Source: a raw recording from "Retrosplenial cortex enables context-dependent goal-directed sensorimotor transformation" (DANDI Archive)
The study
Thirsty head-fixed mice learn to lick for water within 1 s of a 3 ms whisker deflection, but only in one of two background noises (alternating every 20 trials); licking after a 10 ms tone is always rewarded. The authors ask how context changes the flow of cortical activity from sensation to movement.

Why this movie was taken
One excerpt of many sessions from indicator and calcium-insensitive control mice, not chosen for its content. Awake female mouse PB187, jRGECO1a (inferred; brighter means more population calcium), widefield through the cleared skull over left dorsal cortex; no laser listed. One dF/F panel, grey from -2.7% to +8.5%, each pixel's 25th percentile subtracted. Anterior right, lateral up, midline along the bottom; top right corner is outside the brain. Approximate atlas positions (x, y %): whisker S1 (36,42), whisker S2 (34,26), auditory (26,18), tongue/jaw S1 (61,41), tongue/jaw M1 (74,52), whisker M1/M2 (70,81), retrosplenial (43,90). 0-29.85 s, 0.15 s per frame (15 raw frames averaged); 27.8 µm pixels. Brown noise (whisker unrewarded): whisker 2.9 s, no lick response; no-stimulus trials 11.0 and 26.6 s, no lick response; tone 19.0 s, first lick ~19.4 s, water. Other movements are unlisted. Single cells are unresolved; no haemodynamic, motion or bleaching correction, so blood volume and movement also alter brightness.

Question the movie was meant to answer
Does cortical brightness change around the whisker, tone and no-stimulus trials or at other times, and if so where and when?

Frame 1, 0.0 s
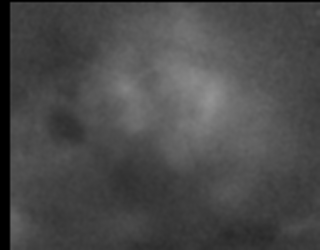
The dorsal cortex of an awake, thirsty mouse is being watched as a sheet of connected areas. Whisker deflections reach whisker S1 and S2 through brainstem and thalamus, tones reach auditory cortex, and both can recruit whisker and tongue/jaw motor cortex, which helps drive licking. When neurons fire, calcium enters through voltage-gated channels and jRGECO1a, presumably the indicator here, brightens, so each spot pools calcium from many cell bodies, dendrites and axons. In this block brown noise tells the mouse that a whisker touch earns nothing, while a tone still earns water. The test is whether a touch stays in sensory cortex or spreads to motor areas, and how that compares with a tone followed by licking.

No listed stimulus has come yet, but the cortex is not uniformly quiet. Whisker S1 and the tongue/jaw S1 region are modestly above their own low baseline, with a fainter patch near whisker M1/M2, while parietal cortex medial to whisker S1 and the medial frontal edge are low. This pattern probably reflects ongoing sensorimotor activity, perhaps from whisking or small mouth movements, which are not listed. Blood volume could also contribute, as it is uncorrected, and one frame cannot separate the two.

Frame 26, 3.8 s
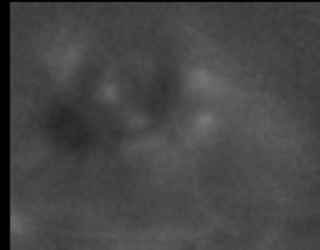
The cortex moves through spontaneous, area-by-area activity before the whisker touch, so the touch arrives on an already changing background. The strongest early episode comes at 0.9 s: the whisker S1/S2 border and tongue/jaw S1 surge together to about 6%, with a weaker patch between tongue/jaw and whisker motor cortex. Raised jRGECO1a signal then shifts to posterior, probably visual, cortex. The S1/S2 border rises again at 2.7 s, just before the touch, and falls at once. Unlisted whisking, mouth movements or changes in arousal could drive this.

Within 0.1 s of the deflection a patch near or behind auditory cortex brightens, and by 3.0 s nearly the whole dorsal cortex is raised. Whisker S1 gains about 3%, but it neither leads nor dominates: probable limb sensorimotor cortex, tongue/jaw areas and whisker motor cortex gain similar amounts, and the anterior S1/S2 border stays low. In trained mice doing a related task, a touch first activates whisker S1 and S2 focally (PMC8285666). This rise looks more like arousal or a body movement set off by the touch or coinciding with it, though a focal response could be hidden within it, and blood volume or motion may add. It halves within about 0.2 s and is mostly gone by 3.8 s. No lick response followed.

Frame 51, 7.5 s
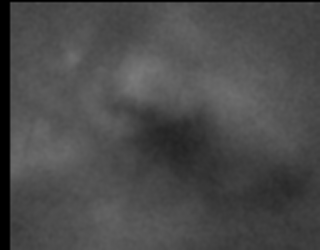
The cortex keeps cycling through spontaneous states with no listed stimulus, and different areas take over within about 0.6 s of each other. Raised jRGECO1a signal sits at the whisker S1/S2 border at 4.3 s, too late for a direct response to the 2.9 s touch. Cortex medial to whisker S1 follows at 4.7 s, then lateral tongue/jaw S1, which reaches about 6% at 5.3 s with tongue/jaw M1 and the lateral frontal band. At 5.7–5.9 s the rise becomes broad and then peaks near or behind auditory cortex, also at about 6%, though no sound is listed. Most of this fades by 6.3 s, and the same patch returns weakly at 6.6 s.

At 6.9 s whisker S1/S2 and tongue/jaw S1 rise together, and by 7.1 s lateral tongue/jaw S1 and M1 are strongly raised, so sensory and motor areas can be co-active without a stimulus. Whisking or mouth movement could drive this, through sensory feedback and motor commands, while the broad rise may reflect arousal. By 7.5 s limb sensorimotor and medial frontal cortex are low. A vessel-like line at 6.3 s warns that blood volume or motion contributes.

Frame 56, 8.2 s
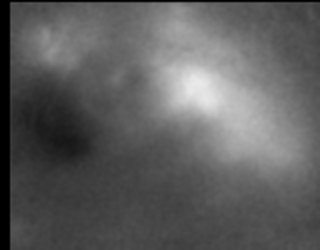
Orofacial cortex activates strongly twice, about 0.5 s apart, with no listed stimulus or lick response. Tongue/jaw S1 leads in intensity while weaker signal covers tongue/jaw M1 and the lateral frontal edge. The first episode is near its brightest at 7.7 s, is almost gone by 7.8 s, and returns from 8.1 s to a broader peak at 8.2 s. Sensory and motor mouth areas rise together at this sampling, so their order cannot be read. Chewing, tongue or jaw movement could cause this, through motor commands and sensory feedback, but so could bursts generated within the orofacial network itself.

Whisker S1, near its border with tongue/jaw S1, drops at 7.8–8.1 s and recovers by 8.2 s, and posterior, probably visual, cortex stays low while cortex behind auditory cortex rises. Lost excitatory drive or local inhibition could explain the lows. The near-complete fall within 0.15 s points to a brief volley. At body temperature jRGECO1a releases calcium at about 14 per second (PMC6422079), so it can fall this fast where calcium clears quickly, although cell-body signals in visual cortex halve in about 0.4 s (PMC4846379). Motion may add, but a calcium-insensitive control mouse shows no such local flashes.

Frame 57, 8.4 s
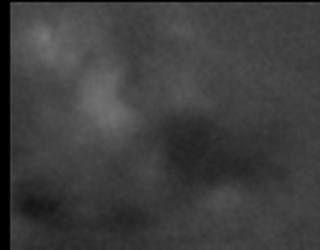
The second orofacial episode ends as abruptly as the first: tongue/jaw S1 and M1 and the lateral frontal edge fall together within one 0.15 s step, leaving only a faint trace in tongue/jaw S1. Excitatory drive probably stopped at the end of a brief burst, perhaps with a mouth movement. That the whole orofacial network switches off as one unit fits shared drive to its sensory and motor parts. The loss is faster than most jRGECO1a signals in cell bodies, so much of it may come from fine processes where calcium clears quickly; motion could add to it.

Other areas do not follow. Cortex behind auditory cortex stays raised, and posterior whisker S1 brightens modestly toward S2, with a barely raised patch near whisker M1/M2. Whisking could link these two, though the motor patch is too weak to rely on. Limb sensorimotor cortex, medial to the mouth areas, is now low. Visual cortex has recovered while the lows lie more medially, near retrosplenial cortex. The change is therefore a redistribution between areas, not a uniform dimming, which a shift of the whole brain would be less likely to produce, and no listed stimulus explains it.

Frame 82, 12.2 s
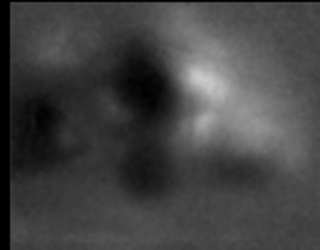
Orofacial and whisker cortex fire in brief, separate flashes before and after a trial with no stimulus, so a touch or tone is not needed for the cortex to reach these levels. At 9.0–9.6 s, visual cortex is raised while tongue/jaw S1 and M1 flash for a single 0.15 s step at about 9.1 s, whisker S1 follows at 9.3 s, and tongue/jaw S1 returns at 9.5 s. The whisker S1/S2 border then reaches about 6% at 9.8 s. By 10.2 s both somatosensory areas are low.

The anterior S1/S2 border has risen again at 10.5 s and the lateral frontal band by 10.9 s, before the 11.0 s trial marker. At about 11.3 s whisker S1/S2, whisker M1/M2 and cortex medial to whisker S1 rise together, and at 11.6 s signal spans the border and tongue/jaw S1. By 12.2 s anterior whisker S1 is deeply low, while tongue/jaw S1 and, more weakly, M1 are high. Whisking and mouth movement would fit, but spontaneous bursts in each network would too. The mouse made no lick response, but 12.2 s falls just after the 1 s response window, so a later lick is possible.

Visual cortex becomes very low by 11.6 s and partly recovers, perhaps through shifting arousal or inhibition. Vessel-like lines at 10.2 s suggest that blood volume or motion contributes.

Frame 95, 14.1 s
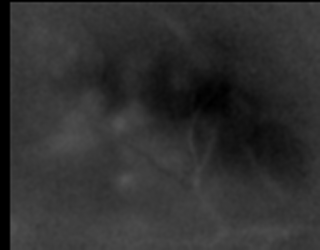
Orofacial cortex reactivates in two strong bouts, interrupted once by whisker cortex, with no listed stimulus. Tongue/jaw S1 exceeds the +8.5% display limit at 12.3 s and stays strong until 12.6 s, with M1 and the lateral frontal band active too. By 12.8 s this shrinks to a medial tongue/jaw patch, while the whisker S1/S2 region, deeply low at 12.2 s, rises along with a weaker patch near whisker M1/M2. This pairing fits whisking better than the one at 8.4 s did. Orofacial signal returns at 12.9 s and at 13.2 s tongue/jaw S1 again passes the display limit, with M1 and lateral frontal cortex strongly raised and whisker S1 and visual cortex low. Probable limb cortex stays near baseline through both bouts, so they look confined to the mouth network. Mouth movements and whisking could drive this, with inhibition or lost drive lowering the other areas. Late licking is possible.

By 13.5 s the surge has mostly collapsed; cortex behind auditory cortex rises at 13.7 s. By 14.1 s tongue/jaw S1 and M1 are unusually low and vessels stand out. Activity-driven blood inflow, which absorbs light about a second later, may deepen this low, and motion may contribute.

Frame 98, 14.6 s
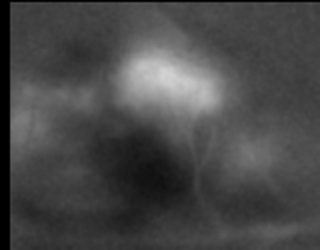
Whisker and orofacial cortex change places within single 0.15 s steps, with no listed stimulus. At 14.3 s whisker S1/S2 rises abruptly while tongue/jaw S1 stays low, and a weaker patch appears just lateral to whisker M1/M2. This is another sensory-motor pairing that whisking could drive.

At 14.4 s most of the whisker rise is gone, and tongue/jaw S1, M1 and lateral frontal cortex fall below the -2.7% display limit. By 14.6 s strong signal spans the anterior whisker S1/S2 border and tongue/jaw S1, with a weak patch medial to tongue/jaw M1, while limb sensorimotor cortex becomes low. Here the two networks rise together, so they do not simply exclude each other. Whisking joined by mouth movement could explain this sequence.

Neurons can raise calcium this fast, and a brief volley in fine processes could also clear this fast, but blood volume should not reverse so quickly. Blood inflow, suggested at 14.1 s, therefore cannot explain most of this low, which may reflect silenced drive. Motion cannot be excluded, but it would have to dim the orofacial areas alone and leave posterior cortex unchanged.

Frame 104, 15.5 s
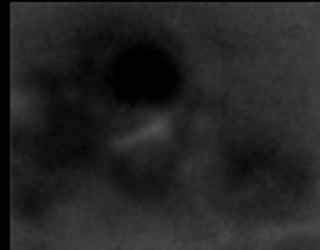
Orofacial cortex switches off and on within about 0.9 s, and then almost the whole dorsal cortex dims at once, with no listed stimulus. The rise across anterior whisker S1/S2 and tongue/jaw S1 shrinks at 14.7 s as auditory cortex and the strip between tongue/jaw M1 and whisker M1/M2 brighten modestly. By 15.0 s tongue/jaw M1 and lateral frontal cortex are low. They recover by 15.2 s, then rise strongly with lateral tongue/jaw S1 at 15.3 s while the S1/S2 border stays low. A new mouth movement could drive this.

At 15.5 s the surge is gone, the S1/S2 border falls below the display limit and visual, auditory and frontal cortex drop too. Averaged over the cortex this fall of about 2.7% is the largest single step so far. So general a loss suggests a brief, cortex-wide pause in firing, as in the synchronised down states of quiet waking, or a shared contribution from motion; blood volume is too slow to explain the whole drop. A narrow strip medial to anterior whisker S1 outlasts these changes and may be a vessel edge or a thin band of active S1.

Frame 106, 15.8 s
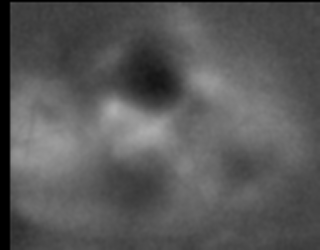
Activity returns across most of the dorsal cortex within about 0.3 s, with no listed stimulus, and the front starts before the back. At 15.6 s lateral frontal cortex near tongue/jaw M1 rises modestly while cortex from visual areas to posterior whisker S1 dims further. By 15.8 s visual cortex reverses strongly, whisker S1 brightens beside it, and lateral tongue/jaw S1 and the lateral frontal band rise too. Onset of whisking or body movement with arousal could recruit these areas together.

jRGECO1a can brighten this fast, but even still-low areas lift, so part of the rise is shared and may reflect motion; vessel lines over visual cortex support some vascular or motion contribution. The anterior S1/S2 border remains lowest, and cortex medial to whisker S1 lags, so the recovery is uneven.

The narrow strip in medial whisker S1 brightens at 15.6 s and broadens into the whisker S1 patch, which favours active cortex over a vessel edge.

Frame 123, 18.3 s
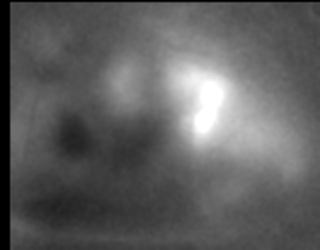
Orofacial cortex reaches one of its strongest activations about 0.7 s before the 19.0 s tone, so this rise cannot be a response to it. The interval opens with the opposite pattern: at 15.9 s posterior cortex peaks, from visual areas through whisker S1 and medial posterior cortex, at about 4–5%, while tongue/jaw M1 and the lateral frontal band fall. At 16.2 s the anterior whisker S1/S2 border, the lowest area at 15.8 s, becomes the brightest, and it peaks again at 16.5 s. A weaker patch between tongue/jaw M1 and whisker M1/M2 rises with it. Whisking could drive this pairing.

Activity then fades. The band recovers weakly as tongue/jaw S1, then the S1/S2 border, turn low. By 17.4 s most of the cortex is dim except a patch of probably visual or parietal cortex behind whisker S1. Such widespread dimming could be reduced arousal, blood inflow or motion; vessel lines support the last two.

Lateral tongue/jaw S1 leads the recovery at 17.9 s, drops out briefly at 18.0 s, and by 18.3 s two adjoining spots exceed the display limit, with M1 raised and the posterior patch now low. Mouth movement is possible, but probable limb cortex stays near baseline, so a wider bodily action is not evident.

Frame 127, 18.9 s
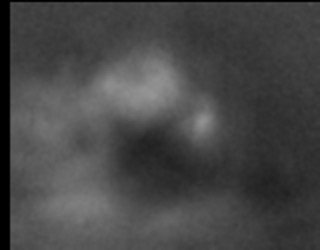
Orofacial activity gives way to whisker cortex just before the tone. Tongue/jaw S1, M1 and the lateral frontal band stay strong at 18.5 s while visual and medial posterior cortex sink below the display limit. At 18.6 s most orofacial signal collapses and whisker S1, toward S2, rises sharply, with a weaker patch lateral to whisker M1/M2. A mouth movement giving way to whisking would fit. The motor patch is gone at 18.8 s as a medial tongue/jaw S1 spot rebrightens beside a still strong whisker patch, so the two networks are active together.

By 18.9 s both sensory patches have mostly faded and frontal cortex is dim, while posterior cortex rebounds from below the display limit and limb sensorimotor cortex turns low. Areas reverse in opposite directions within one 0.15 s step, which suits rapid switching of drive between networks better than a shared shift of the brain, though motion may contribute.

Auditory cortex is not raised. Tongue/jaw S1 is now only modestly active, so the 19.0 s tone arrives just after a strong orofacial bout has ended.

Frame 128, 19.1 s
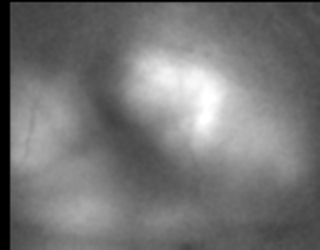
Orofacial cortex activates strongly just as the tone arrives, about 0.3 s before the first detected lick. Tongue/jaw S1 goes from one small medial spot to beyond the display limit within one 0.15 s step, and the anterior whisker S1/S2 border rises with it. Tongue/jaw M1 and the lateral frontal band rise more weakly. The tone may have recruited licking circuits, with motor commands and early jaw movement driving tongue/jaw S1 before the tongue reaches the spout. However, similar surges came without a stimulus at 13.2 and 18.3 s, so one trial cannot prove the link.

Auditory cortex shows no clear local peak; its response may be weak, brief or lost in the averaging. Central and posterior whisker S1 is now low, so this is not a general sensory rise. Visual cortex brightens, perhaps through arousal, but a vessel line there and the lift of even dim areas suggest that motion or blood volume adds to the signal.

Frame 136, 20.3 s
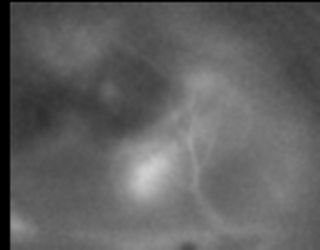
Activity spreads from orofacial to limb cortex before the first detected lick, builds through it, then fades across most areas. At 19.2 s tongue/jaw S1 remains very strong with M1 and the lateral frontal band, central whisker S1 is low, and medial, probably limb, sensorimotor cortex climbs from about 1% to 5%. By 19.5 s, just after the first lick at about 19.4 s, this focus exceeds the display limit. Its early start suggests that posture or paw movement, or preparation for it, begins as the mouse initiates licking rather than as a result of drinking. Cortex near whisker M1/M2 rises too, to about 3%, but less than its neighbours. In a related task an auditory cue also excites all recorded regions rapidly (PMC8285666).

A patch at or behind auditory cortex climbs steadily from 19.2 to 19.5 s, late for a direct response to a 10 ms tone; licking, reward or arousal could drive it.

Lateral tongue/jaw S1 then fades over about 0.6 s, more like typical jRGECO1a decay than earlier abrupt losses. The limb focus drops faster, then partly rebrightens at 20.3 s, perhaps with another movement. From about 19.7 s a branching vein and the midline sinus stand out, so blood adds to the signal; the vein stays within about 16 µm, so sideways motion is small.

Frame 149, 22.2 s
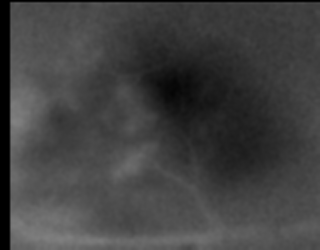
Limb-related activity spreads and fades, posterior sensory areas take over, and orofacial cortex then sinks into a deep low about 3 s after the tone. From 20.3 to 20.6 s the limb focus broadens toward tongue/jaw S1, then fades over roughly a second, slowly enough for jRGECO1a clearance; a paw or posture movement during drinking is likely. By 21.3 s auditory and visual cortex brighten, too late for a direct tone response; arousal or sounds made by licking could drive them.

At 21.9 s a small whisker S1 patch rises beside a low at the anterior S1/S2 border. By 22.2 s it has faded and the low covers tongue/jaw S1 and M1, perhaps because drive stops after drinking, although motion or absorbing blood could deepen it.

The midline sinus and a branching vessel stand out from 21.3 to 21.9 s. Better-oxygenated blood draining active cortex would transmit more red light, so a delayed vascular response to licking is plausible, but motion is not excluded.

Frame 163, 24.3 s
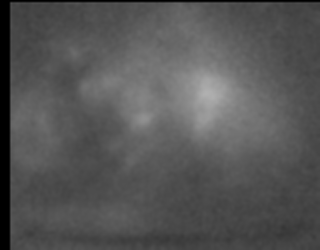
Whisker cortex leads a reactivation about 4 s after the tone, and orofacial cortex follows, with no listed stimulus. At 22.5 s the orofacial low eases and a small spot in medial whisker S1 brightens, but visual cortex falls below the display limit at about 22.7 s and tongue/jaw S1 dips again. The spot returns and widens by 22.9 s beside a low anterior S1/S2 border. At 23.3 s medial whisker S1 peaks at about 4%, with weaker signal spreading toward S2, and visual cortex reverses. Much of this fades by 23.6 s, leaving patches in whisker S1/S2 and behind whisker S1.

Tongue/jaw S1 then rises from 24.0 s and is strongest at 24.3 s, with weaker M1 signal and a new rise in whisker S1/S2. Whisking followed by mouth movement is plausible, but whisker M1/M2 shows no clear partner patch.

The midline sinus and a branching vessel turn from bright to dark by 23.6 s. Falling blood oxygenation as the response to licking ends could do this, though motion remains possible.

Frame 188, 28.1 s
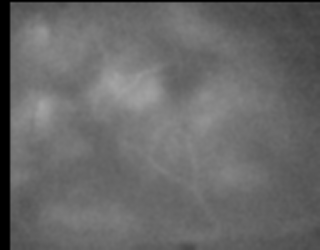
Orofacial and whisker cortex are active before and after the second no-stimulus trial, so activity here does not require a touch or tone. At 24.9 s, visual cortex and medial whisker S1 are raised while the anterior S1/S2 border and tongue/jaw M1 are low. By 25.5 s that border reverses, joined by probably limb S1 and posterior whisker S1, and most of this fades by 26.1 s.

Tongue/jaw S1 and whisker S1/S2 rise together from 26.3 s, about 0.3 s ahead of the 26.6 s marker. As the marker falls, cortex at or behind auditory cortex jumps within 0.15 s to nearly 7%, its strongest in the movie so far, and limb and medial cortex lift too. No sound is listed, so an unlisted noise, arousal or spontaneous activity must be responsible. By 27.2 s most areas are low. Tongue/jaw S1, M1 and whisker S1/S2 recover at 27.5–27.9 s, partly inside the response window yet without a lick response and less intensely than around the tone. Jaw movement or whisking without spout contact could explain this.

By 28.1 s whisker S1 toward S2 dominates, with weak signal between tongue/jaw M1 and whisker M1/M2, which would fit whisking. Much of cortex also lifts, perhaps through arousal, but a vessel that turns from dark to bright suggests blood or motion contributes.

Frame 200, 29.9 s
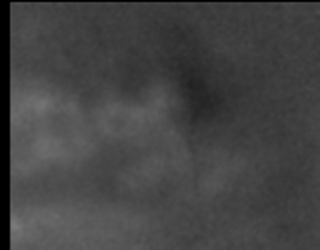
Visual cortex holds raised activity for more than a second while whisker cortex switches repeatedly, with no listed stimulus. Whisker S1/S2 is strongest at 28.2 s, when its border nears 5.5% and a weaker patch appears between tongue/jaw M1 and whisker M1/M2, a sensory-motor pairing that whisking could drive. The visual signal widens by 28.7 s and persists through 29.3 s, which suits sustained calcium, probably from aroused or moving brain states. Whisker S1 fades at 28.4 s, breaks into several patches along the S1/S2 border at 28.7 s while limb S1 is low, then rises broadly again at 29.3 s, without a clear motor partner and with cortex behind auditory cortex also raised.

By 29.6 s nearly all areas dim, with whisker and tongue/jaw S1 lowest. Lost drive may contribute, but so general a fall suggests motion or blood too. Medial whisker S1 recovers weakly by 29.9 s while tongue/jaw S1 stays low.

Across the movie, cortical activity is mostly unlinked to listed stimuli. The tone-and-lick sequence recruited orofacial then limb cortex. The unrewarded touch was followed by a brief, broad rise in which whisker S1 did not stand out, and single trials cannot test context.

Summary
Mouse dorsal cortex is a sheet of connected sensory and motor areas. Neuronal firing admits calcium, and jRGECO1a (inferred) reports it as brightness pooled over many cells. In this thirsty, awake mouse, activity kept shifting between areas. Orofacial cortex (tongue/jaw S1, M1 and the lateral frontal edge) surged as one unit without a listed stimulus at 5.3, 7.7–8.2, 9.1, 12.3–13.2, 15.3 and 18.3 s, several times for only one 0.15 s step. Whisker S1/S2 flashed too, usually with a frontal patch near whisker M1/M2, sometimes as orofacial cortex fell and sometimes together with it. Self-generated movements or spontaneous network bursts could drive this.

The unrewarded touch at 2.9 s was followed by a brief, broad rise and no lick response. Around the 19.0 s tone, tongue/jaw S1 rose strongly before the first lick (~19.4 s). Medial, probably limb, cortex joined from 19.2 s and was still active at 20.3 s. An orofacial low followed at 22.2 s, then renewed cycling, including sustained visual activity at 28.7–29.3 s. Motion and blood volume probably shape some changes.

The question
The movie answers partly. Brightness clearly changes around the tone: tongue/jaw S1 surges at 19.1 s with M1 and lateral frontal cortex, and limb cortex follows at 19.2–20.4 s. Auditory cortex shows no clear early peak. After the touch, nearly all areas rise by 3.0 s, whisker S1 and whisker motor cortex by about 2–3% each, then fade within about 0.6 s. Whisker S1 neither leads nor dominates, so a touch response cannot be separated from arousal or movement. Both no-stimulus trials include activity (11.3–12.2 and 26.3–27.9 s), partly begun before the second marker, and comparable changes occur between trials (13.2, 15.8 and 18.3 s). What sets the tone apart is less the orofacial peak than its spread to limb cortex and its slow decay. A causal link is still unproven from one trial, and with only the unrewarded context, context effects cannot be judged.

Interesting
1. Two sensory-motor pairs flicker largely on their own: tongue/jaw S1 with M1, and whisker S1/S2 with frontal cortex near whisker M1/M2. They do not simply trade activity: in large joint steps the S1/S2 border and tongue/jaw S1 moved the same way 24 times and oppositely 5 times. Each pair may share input or movement. I am fairly sure of the pairing, but not the cause. Face video with lagged correlations, then silencing one area, would test this.

2. Limb cortex becomes strongly active from 19.2 s, before the first detected lick, and rebrightens by 20.3 s, yet stays near baseline in the orofacial surges at 12.3–13.4 and 18.3 s. Reward-seeking may engage paws or posture, rather than only the tongue. The focus is clear, but its limb identity and cause are tentative. Paw tracking and functional mapping across many rewarded and unrewarded licks would help.

3. Flashes that rise and collapse within 0.15–0.3 s fill 7.5–19 s, whereas signals are smooth during licking, with steps in whisker S1 about four times smaller. Quiet waking with synchronised bursts may give way to an active state; whisking is known to reduce fast correlations between the barrel cortices (PMC8253780). The indicator can unbind fast enough (14 per second, PMC6422079), though cell-body signals usually decay more slowly, and a tdTomato control mouse lacked such local flashes, so brain motion is unlikely to be the main cause. Vessels, by contrast, brighten from 19.7 s and darken by 23.6 s, as blood oxygenation could do. I am moderately confident in this. Pupil and face video, local field potentials, reflectance imaging and faster sampling could decide.

